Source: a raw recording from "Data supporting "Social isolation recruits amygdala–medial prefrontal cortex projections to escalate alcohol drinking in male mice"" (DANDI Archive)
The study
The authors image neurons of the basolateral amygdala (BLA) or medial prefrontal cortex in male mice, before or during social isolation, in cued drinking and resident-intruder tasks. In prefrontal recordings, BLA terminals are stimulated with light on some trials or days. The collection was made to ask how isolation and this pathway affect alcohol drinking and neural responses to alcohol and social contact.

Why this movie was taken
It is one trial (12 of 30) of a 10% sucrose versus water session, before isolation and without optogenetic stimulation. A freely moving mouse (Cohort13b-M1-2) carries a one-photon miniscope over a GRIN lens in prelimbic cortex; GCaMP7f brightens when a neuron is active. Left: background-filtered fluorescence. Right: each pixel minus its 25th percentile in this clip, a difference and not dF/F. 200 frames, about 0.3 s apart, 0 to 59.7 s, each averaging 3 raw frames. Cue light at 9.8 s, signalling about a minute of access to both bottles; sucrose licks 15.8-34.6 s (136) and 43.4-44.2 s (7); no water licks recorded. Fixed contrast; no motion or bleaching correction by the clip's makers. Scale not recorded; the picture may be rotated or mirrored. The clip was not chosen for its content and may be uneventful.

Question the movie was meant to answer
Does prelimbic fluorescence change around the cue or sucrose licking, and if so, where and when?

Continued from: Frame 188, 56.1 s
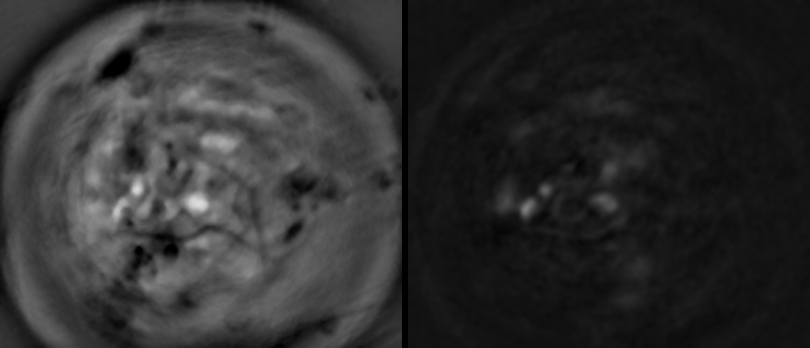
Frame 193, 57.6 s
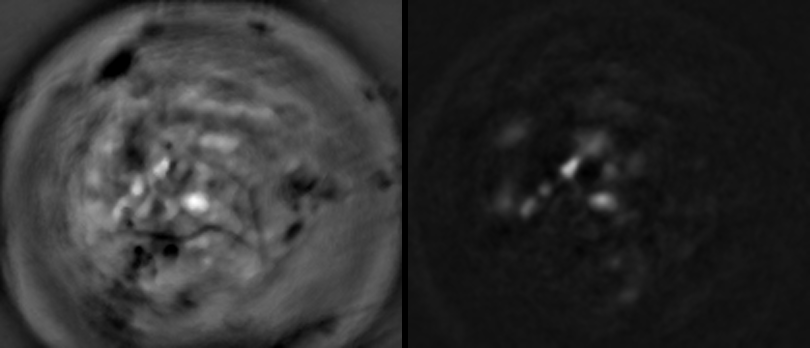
Prelimbic activity shifts within the local group: one cell ramps up, the neuron that dominated before the cue follows, and the left-hand sources recruited just before begin to fade. Up and to the right of the compact left cell, the elongated source beside the central neuron is faint at 56.7 s, clear by 57.0 s and climbs to 57.6 s, suggesting repeated spiking. A diffuse patch beside it rises on a similar schedule and may be neuropil or deeper cells.

The formerly dominant neuron weakens until about 56.7 s, then rises sharply to 57.6 s, which fits a fresh burst. These two cells also rose together before the 43.4 s licks and were both active before the cue, but no licks are recorded now, so their activity is not specific to imminent drinking; shared movement or state input is possible. The pairing is loose, since the elongated cell also fired without its partner near 39 s. The source above the formerly dominant neuron peaks around 56.4-57.0 s and then dims, so the drive is not uniform. Vessel outlines fade as the two cells brighten, making motion an unlikely cause.

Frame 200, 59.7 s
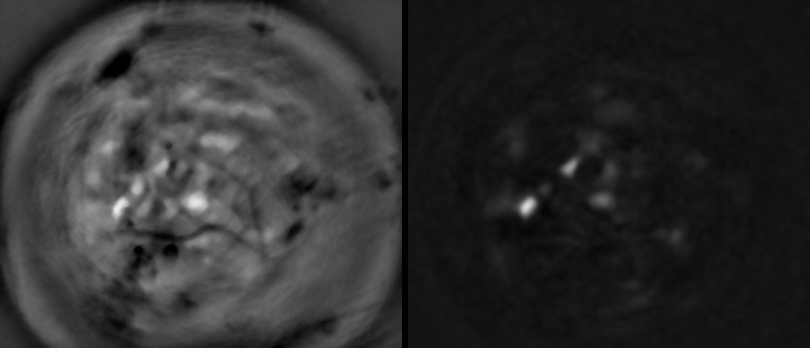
As the clip ends, prelimbic activity swaps again: the onset group's left member, holding a lower level until about 58.5 s, fires anew and climbs from 58.8 s to become the strongest source by 59.7 s, nearly twice as bright as at the first licks. A rise lasting over a second probably reflects repeated spiking. The elongated cell and the formerly dominant neuron peak near 57.6-57.9 s and then decline slowly together, so shared drive to them remains plausible. The compact source to the elongated cell's right, the one that followed the cue, peaks briefly near 58.2 s. A weak one far along the vessel at 59.7 s is uncertain, since vessel outlines at 59.1 s suggest slight motion.

With no licks for 15 seconds, ongoing state or movement is the likelier driver. Across this trial, two sources stepped up just after the cue, and the first bout coincided with recruitment of five sources, mainly carried on by the central neuron, while the earlier dominant cell faded faster. The compact cue candidate and the left member of the drinking group have both since fired with no cue or lick, so neither is specific to those events, and only repeated trials could establish tuning to cue or sucrose.

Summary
In this awake mouse, prelimbic neurons, probably mostly pyramidal, fired as small, changing sets, and GCaMP7f reported the calcium entering with their spikes. Before the 9.8 s cue, one dominant neuron stayed bright while neighbours came and went. Two sources stepped up at 10.2-10.5 s and faded before drinking. Licking began at 15.8 s, and five sources rose by 17.1 s while the dominant neuron, already dimming, halved between 15.9 and 17.1 s. The central neuron peaked near 20.4 s, then faded with a time constant of 9-10 s until licking stopped and about 6 s afterwards. The upper-right member rebounded at 21-22 s and 31 s, and a below-vessel source surged at 31-33 s. Turnover continued after drinking, with rises before, during and after the brief 43.4-44.2 s visit and again from 55 s.

Several sources recur. The dominant neuron fired again near 42.6 and 57.9 s. The compact cue candidate fired again near 46.2, 50.4 and 56.4 s. The drinking group's left member returned near 55.8 s and was the strongest source at 59.7 s; the compact left cell bright at 45.3 s is a separate cell.

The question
Partly. Fluorescence changed in particular cells around both events, without a visible field-wide rise, although the background filtering would hide a broad one. Two sources brightened about 0.4 s after the cue, but that many onsets in such a window is no more than this clip's own turnover predicts, and one of the two fired three more times with no new cue. The clearer change is at first licking: five sources scattered above the vessel brightened together at 16.2-17.1 s, one of them weakly active since 13 s. Five onsets in 1.2 s is more than expected for that moment (about 1% if each source's onsets are shifted at random), but a comparable cluster appeared near 56 s without licking. Lingering activity elsewhere, including the dominant neuron's, fell faster at the same time, so suppression is possible too. The central neuron is the best consumption candidate: it rose only during the first bout, though the seven later licks raised neither it nor the other four. One trial, without water licks or movement data, cannot assign tuning to sucrose, licking or reward.

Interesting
1. The dominant neuron and the elongated cell up and to its left are active at 0.0, 45.3 and 59.7 s but near their low levels at 18.6 and 33.3 s. They could belong to an ensemble favouring non-drinking states, opposed to the central neuron; rat prefrontal units both rise and fall at lick onset (PMC3622888). Both are also low near 54 s without licking, and the elongated cell can fire alone, so confidence is low. Extracting cells across all 30 trials with tracked behaviour would test it.

2. Almost every source, whatever drove it, rises in about a second and fades smoothly over several seconds (median time constant about 4.6 s here, and 3.6-5.2 s in four other recordings of the dataset), whereas this indicator's signal halves in about 0.1 s after a stimulus in mouse visual cortex (PMC10060165). Slow calcium clearance, perhaps through indicator buffering, is as likely as tapering spiking, so only rises and unusually slow fades say much about firing. The central neuron's fade, twice as slow as typical until licking ended, is the best sign of sustained firing here; confidence is moderate. Spike inference calibrated with electrophysiology, and varied sucrose concentration or satiety, would help.

3. The below-vessel source surges more than three seconds before the first bout ends, yet the brief second visit brings no comparable surge. It may encode accumulated consumption or preparation to stop; its glow after the bout may be only slow calcium clearance. Confidence is low; aligning trials to bout end and lick count, with bouts interrupted experimentally, could separate these.

